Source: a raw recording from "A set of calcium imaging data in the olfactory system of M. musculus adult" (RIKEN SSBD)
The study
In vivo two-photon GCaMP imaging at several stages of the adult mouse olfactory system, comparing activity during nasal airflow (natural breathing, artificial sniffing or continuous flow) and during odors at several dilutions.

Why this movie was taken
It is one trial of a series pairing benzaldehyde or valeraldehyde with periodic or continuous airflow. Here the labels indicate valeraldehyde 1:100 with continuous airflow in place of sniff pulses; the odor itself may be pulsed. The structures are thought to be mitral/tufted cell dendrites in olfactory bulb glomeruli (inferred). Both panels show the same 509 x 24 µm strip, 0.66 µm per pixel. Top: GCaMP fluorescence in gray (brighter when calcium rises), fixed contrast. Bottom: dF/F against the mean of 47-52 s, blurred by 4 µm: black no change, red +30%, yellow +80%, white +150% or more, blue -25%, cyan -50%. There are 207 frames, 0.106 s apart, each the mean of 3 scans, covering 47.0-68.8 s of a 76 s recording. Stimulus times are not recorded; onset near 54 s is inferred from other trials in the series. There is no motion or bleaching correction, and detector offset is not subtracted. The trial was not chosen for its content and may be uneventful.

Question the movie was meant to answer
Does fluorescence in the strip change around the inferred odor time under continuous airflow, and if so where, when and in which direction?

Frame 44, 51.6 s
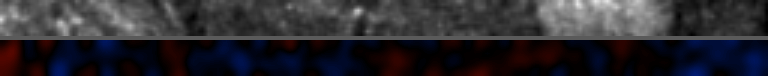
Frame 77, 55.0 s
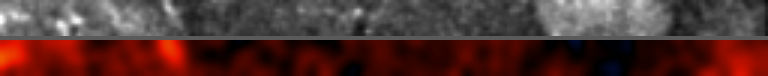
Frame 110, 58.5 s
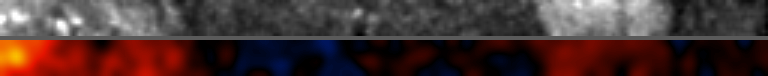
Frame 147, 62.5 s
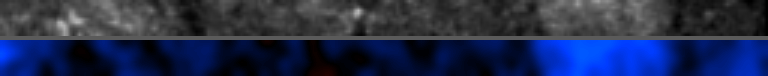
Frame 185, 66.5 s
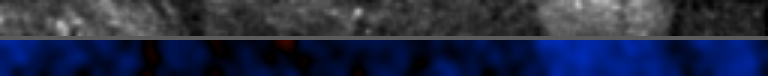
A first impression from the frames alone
Suppression is already present between bursts, before the train ends. Seen: the centre of the bright glomerulus is below baseline in the trough at 55.7 s, about a second after the first burst, and the whole glomerulus is lowered at 56.3 and 56.9 s. The coarse domain is below baseline at 57.6, 59.4 and 60.0 s, while the far-edge spot and the oblique strand beside it stay raised. Each excitation therefore seems to be followed by an undershoot. Inference: the large dip after the train may be the same process no longer interrupted by bursts, rather than a separate response to stimulus offset. Part of the fall in burst peaks (28-30% to 19%) may then be a falling floor instead of weaker excitation.

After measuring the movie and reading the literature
Small dips between bursts, deeper fall after odor
In this trial one olfactory-bulb unit and its dim neighbour sink slightly below their starting level between odor-locked bursts and fall much further when the bursts stop, but a direct repeat did not show the small dips in the main unit, and it is not shown that both falls are one process.

Two tests stand against a strong claim, and one cannot be run. Burst number never varies, so its effect on the final dip is untestable. The direct replicate does not repeat the small undershoot in the bright glomerulus. A prediction of the final level from the train alone succeeds in only 3 of 6 bright trials and 2 of 6 trials of the neighbouring domain, and foresees dips that do not occur.

What is seen: in movie 133 the bright glomerulus fires about ten bursts 0.6 s apart. Its late troughs average -0.09, outside the range that the same sampling gives before odor, with 8 of 9 negative. The dim domain beyond it reaches -0.22, part of it drift from before odor. The coarse domain stays within noise in the frames the reader chose. Averaging of scans cannot easily create these troughs, since further averaging makes them shallower.

Of the other five movies, only 129 shows a bright undershoot clear of its null. 132 has an equally deep final dip with troughs at baseline, and above its local pre-odor level. Trough depth does not rank the dips: the correlation over six trials vanishes without trial 128. The reader's 'each excitation is followed by an undershoot' is therefore not a consistent rule.

What is inferred: calcium from each burst has not decayed when the next begins, so a lower floor could be hidden. In 133 the last fall overlays earlier falls and then continues without an obvious kink. When the start time of a floor is left open, an early start fits better than one at the train's end in 4 of 4 bright trials that end below baseline, and in neither of the two that do not. In one valeraldehyde movie another glomerulus is held at about half its baseline throughout the train without bursts. Against this, the dim domain prefers an early floor even in two trials with almost no dip, so pulse-shape misfit can imitate one. The coarse domain dips with no in-train sign in 133 and 132. A per-burst undershoot fails in bright (1 of 6) but does better than a steady floor in the dim domain (4 of 6).

The deep bright dip occurs in 3 of 3 valeraldehyde and 0 of 3 benzaldehyde movies, which argues against a valve artefact. Cause (less input or more inhibition) is untested. All movies share one field of view.

The nearest paper opened, PMC8059884, already describes suppressive and biphasic glomerular responses; PMC6597857 describes inhalation-linked suppression. Only the hidden-floor reading of the dip is left as new, and the source paper could not be read.

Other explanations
1. Cumulative undershoot added by each burst (the reader's 'each excitation is followed by an undershoot'): about 20%. Its train-only interval contains the observed level in 1 of 6 bright trials (-0.22 predicted in 133, -0.48 observed), against it; but in 4 of 6 E trials, better than the step floor's 2 of 6. It therefore remains open for E.

2. A separate response at train offset, with small in-train undershoots of other origin: about 30%. For: the coarse domain dips in 133 and 132 (-0.24, -0.28) with no undershoot, and the start-time test prefers late in 132 and 131 coarse and is indifferent in 133 and 129 (early in 135 and 128); no replication in 132 bright. Against: start-time test in bright. A generic valve or airflow artefact is unlikely, since the deep bright dip occurs in 3 of 3 valeraldehyde and 0 of 3 benzaldehyde movies.

3. Drift, bleaching or axial focus: about 5% as main cause, contributing to E. Lateral shift is at most 0.05 px and changes are domain-specific; axial movement was not measured.

4. Less receptor or glutamate drive versus interneuron inhibition: not separable here (inference).

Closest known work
Nearest: PMC8059884 (opened by passages): glutamate and calcium imaging on mitral/tufted dendrites; suppressive (7.2%) and biphasic (3.5%) glutamate responses, and suppressive calcium responses usually accompany reduced glutamate. Same: suppression and excitation mixed in one glomerulus over repeated sniffs. Left as new: only the question whether a post-train dip is a floor already present between bursts, which the passages read do not address.

PMC6597857 (opened): artificial inhalation, GCaMP6f; inhalation-linked suppression in 8 of 93 mitral and 5 of 240 superficial tufted cell-odor pairs; detection depends on baseline activity. Differs: single cells, 0.25 Hz, no train-offset analysis in the passages read.

PMC3610170 (opened): predicts glomerular signals by summing sniff transients with habituating amplitudes; no negative component in the passages read.

PMC5179112 (opened): respiration-linked excitation followed by inhibition; electrophysiology and optogenetics.

PMC4672005, PMC8127944 (opened): adaptation, plume tracking; no matching passage. PMC4585128 (search abstract only): habituation after 30 s odor reflects reduced peripheral input.

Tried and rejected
Free boxcar fits did not converge and used a wrong period (0.593 s); replaced by grid search with non-negative amplitudes at 0.602 s. Minimum-picking biases troughs negative (pre-odor minima -0.05 to -0.10 in bright), so fixed-phase sampling with a matched null was used. Phase-plane floor estimates within the train were unusable. Train-only extrapolation failed its specificity check. The six-trial trough-dip correlation does not survive leaving out 128. Raw-data handling: averaging more frames makes troughs shallower (133 bright -0.092 to -0.045, E -0.222 to -0.194), so averaging of three scans should hide rather than create undershoots. The measurements use the gray panel, not the blurred color panel, and the color panel agrees. The baseline window does matter: it accounts for part of E and changes the sign in 132 bright. The excerpt ends at 68.8 s, so full recovery is not seen.

